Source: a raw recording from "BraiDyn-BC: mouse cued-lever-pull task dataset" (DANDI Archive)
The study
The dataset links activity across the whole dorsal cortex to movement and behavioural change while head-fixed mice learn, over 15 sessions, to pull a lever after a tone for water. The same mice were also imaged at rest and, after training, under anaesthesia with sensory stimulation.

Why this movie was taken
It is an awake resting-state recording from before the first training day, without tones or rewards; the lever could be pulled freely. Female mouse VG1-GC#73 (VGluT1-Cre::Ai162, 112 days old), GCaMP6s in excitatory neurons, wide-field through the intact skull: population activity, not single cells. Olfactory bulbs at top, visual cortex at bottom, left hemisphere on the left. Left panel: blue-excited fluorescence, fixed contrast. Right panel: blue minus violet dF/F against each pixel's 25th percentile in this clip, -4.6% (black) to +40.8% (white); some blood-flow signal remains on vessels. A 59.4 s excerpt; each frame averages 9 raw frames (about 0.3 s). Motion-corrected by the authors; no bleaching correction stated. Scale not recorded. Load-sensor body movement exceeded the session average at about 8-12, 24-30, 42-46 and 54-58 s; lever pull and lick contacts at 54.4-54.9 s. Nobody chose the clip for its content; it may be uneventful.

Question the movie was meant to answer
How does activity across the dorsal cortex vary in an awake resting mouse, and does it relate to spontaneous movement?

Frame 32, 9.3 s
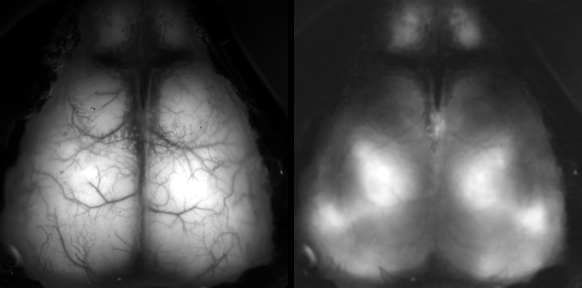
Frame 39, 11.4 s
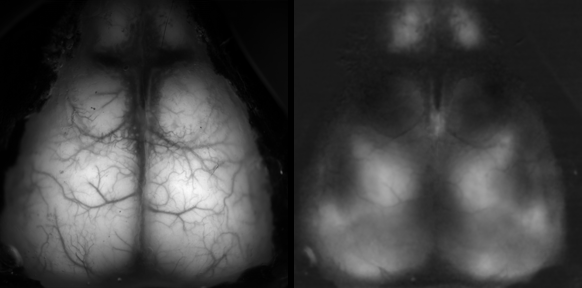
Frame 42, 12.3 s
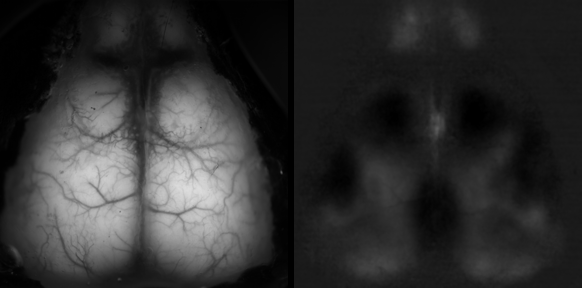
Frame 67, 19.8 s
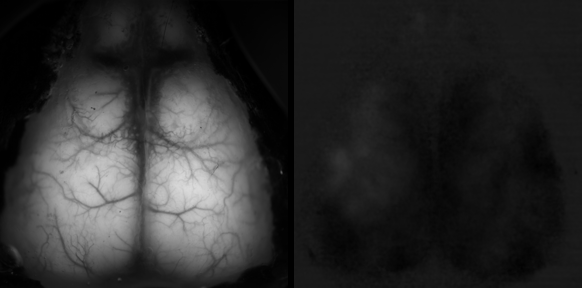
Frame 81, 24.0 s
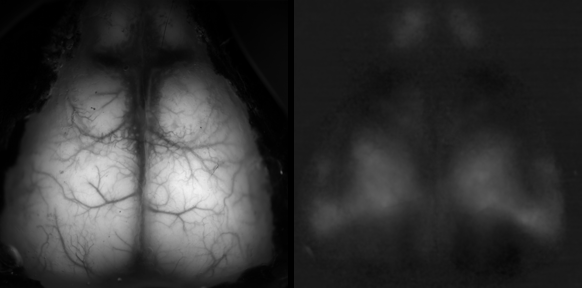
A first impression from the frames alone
The frontal-lateral network active in quiet is low or suppressed in postural bouts but recruited with the lever-lick action. Rounded frontal territories on both sides stay dim while neighbouring cortex rises (24.9-27.0 s, darker on the left; 44.1 s). With lateral somatosensory patches, they fall below reference at 12.3 s. Similar areas form the quiet-period frontal-lateral pattern (16.8, 37.2, 39.0 s). In bout 4, with lever and lick contact, the frontal territories brighten strongly (54.9 s). Inference: this may be an orofacial/forelimb action network that is disengaged or inhibited during postural movement, beyond simply lacking feedback. Delayed blood volume could exaggerate the negative phase, but the left frontal disc is already dark early in bout 2.

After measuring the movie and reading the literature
Frontal cortex weak in body movement, stronger at licks
In one minute from a resting head-fixed mouse, two frontal patches of cortex rose only weakly in three body-movement bouts and about three times more in the one bout with a lever pull and a lick, but they were not clearly suppressed, the side patches did not show the same difference, and licking was not shown to be the cause.

Two parts of the finding fail. The lateral patch rises as much in bouts without a lick as in the bout with one (12.6, 12.9, 9.5 vs 12.8%), so the pair is not recruited as a unit. And the frontal discs are not suppressed as a whole: their medians rise over pre-bout quiet in 3 of 3 postural bouts, with only the darkest part falling in one. Licking as the cause is untested here, because lever and lick coincide in a single bout and face video was unavailable.

What is seen: limb cortex rises 34-41% in three bouts while the discs reach 5-11%; in bout 4 the discs reach 20-21%, also in blue light alone. In quiet, frontal and lateral areas fluctuate together (r 0.87-0.89). Image shift is at most 0.05 px.

Values below reference come after bouts. The reference is a 25th percentile, so some negatives are expected, but frontal values after two of four bouts go beyond all 105 quiet frames; lateral values hardly do. Some 45-90% of those frontal dips comes from subtracting violet. This does not generalise: dips in mice #52 and #119, and one of three in the trained recording, stay in blue.

Across five awake movies of four mice, the late frontal/limb ratio is below 0.4 in 12 of 13 sustained bouts, and fast frontal fluctuation is lower inside bouts in 5 of 5, one with three frames. High-load periods have more frontal signal than quiet ones in 4 of 5; #122 is opposite. Lateral cortex follows limb cortex nearly as well as frontal cortex.

Frontal cortex rises at 8 of 8 lick contacts, five from one mouse, but limb cortex rises too. Licks do not predict the frontal/limb ratio over all events (p = 0.37, 0.56). In events of at least 2 s, p = 0.029 pooled but 0.08 within movie. Strong lick-free events occur in 2 of 4 other awake movies, partly meeting the refuter. Frontal cortex also rises 1 s before contact in the main movie.

Averaging to 0.3 s blurs order, a 59 s excerpt gives one lick bout, and the displayed subtraction deepens dips; none of these makes the blue-only bout contrast.

Nearest opened paper, PMC10592480, already reports strong resting activity in anterior lateral frontal and lateral somatosensory cortex, minimal net frontal activation and lower frontal variance in locomotion. Frontal signals with licking bouts are known (PMC7332290). The source passages read do not report the contrast. What is left is one lever-lick bout in a resting mouse.

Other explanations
1. Active inhibition or disengagement in postural movement (7%). For: reduced variance; darkest disc parts fall in 1 of 3 bouts; high-load frontal below low-load in mouse #122 (2.9 vs 7.6%). Against: disc medians rise in 3 of 3 bouts; high-load exceeds low-load in 4 of 5 awake movies. Scattered limb light could hide a small fall.
2. Haemodynamic or subtraction artefact. For the main movie's frontal post-bout dips: likely a large part (70%), 45-90% by a check. Not general: in mouse #52 the 55.5-56.1 s dip stays in blue (-1.9/-3.2 vs -3.3/-3.0), in #119 at 14.4 s (-1.7/-2.7 vs -2.1/-2.9), and in the trained recording two dips vanish in blue while one is larger in blue (-3.4/-3.9 vs -2.2/-2.2). Blue itself also carries blood signal. For the bout contrast: under 5%, as it is in blue alone.
3. Lick-specific recruitment (15%). For: 8 of 8 contacts. Against: tests above; lick-free frontal peaks of 18.4% (trained recording, 53 s) and up to 31% (#122). Undetected mouth movement could explain these.
4. General onset or arousal transient (35% as contributor). For: whole cortex brightens at contacts in #119. Against: bouts 1-3 of the main movie start without one.
5. Forelimb/lever drive alone (10%). Against: pulls with little frontal signal in #119, the trained recording (27.4 s, 2.0%) and #122 (50.5 s, 0.5%). In bout 4 lever and lick coincide and cannot be separated.

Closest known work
PMC10592480 (opened, passages): nearest. Wide-field jRGECO1a mice resting and running. Same: dynamic resting activity strongest in anterior lateral frontal, lateral somatosensory and visual cortex; strong hindpaw but "only minimal net activation" of anterior lateral frontal cortex in locomotion; frontal variance falls in locomotion; grooming activates mouth and forepaw areas. Differs: running wheel, other indicator, no lick/lever contrast. Left as new: only that one bout with lever and lick recruits the discs in an untrained resting mouse, which is one event and expected from lick studies.

PMC8285666 (opened, passages): transient fall in tongue/jaw cortex in trained mice withholding licks, with electrophysiology. Differs: whisker-evoked, task.

PMC7332290 (opened, passages): licking bouts come with anterolateral motor signals and large body movements. Differs: rewarded task.

PMC10120783 (opened, passages): spontaneous and motorised walking; S1 most activated in steady walk. Differs: no licking.

PMC10255067 (abstract only): units in the face/mouth field of anterolateral motor cortex during spontaneous licking and forelimb movement.

PMC6859494 (abstract only): tongue-jaw motor cortex encodes licking direction.

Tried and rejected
Suppression in bouts: rejected as main account. Lick specificity: not established. Lateral patches as bout-4-recruited: not supported for the ROI measured. Lever alone: not supported. My earlier statement that post-bout dips are mainly haemodynamic is narrowed to the frontal discs of the main movie. Regression with inferred violet gave unstable, sometimes negative slopes and is not relied on. Background violet was noise. Frontal-seed map under anaesthesia was near-global and uninformative. Checks did not return some papers I sought; those are not used.

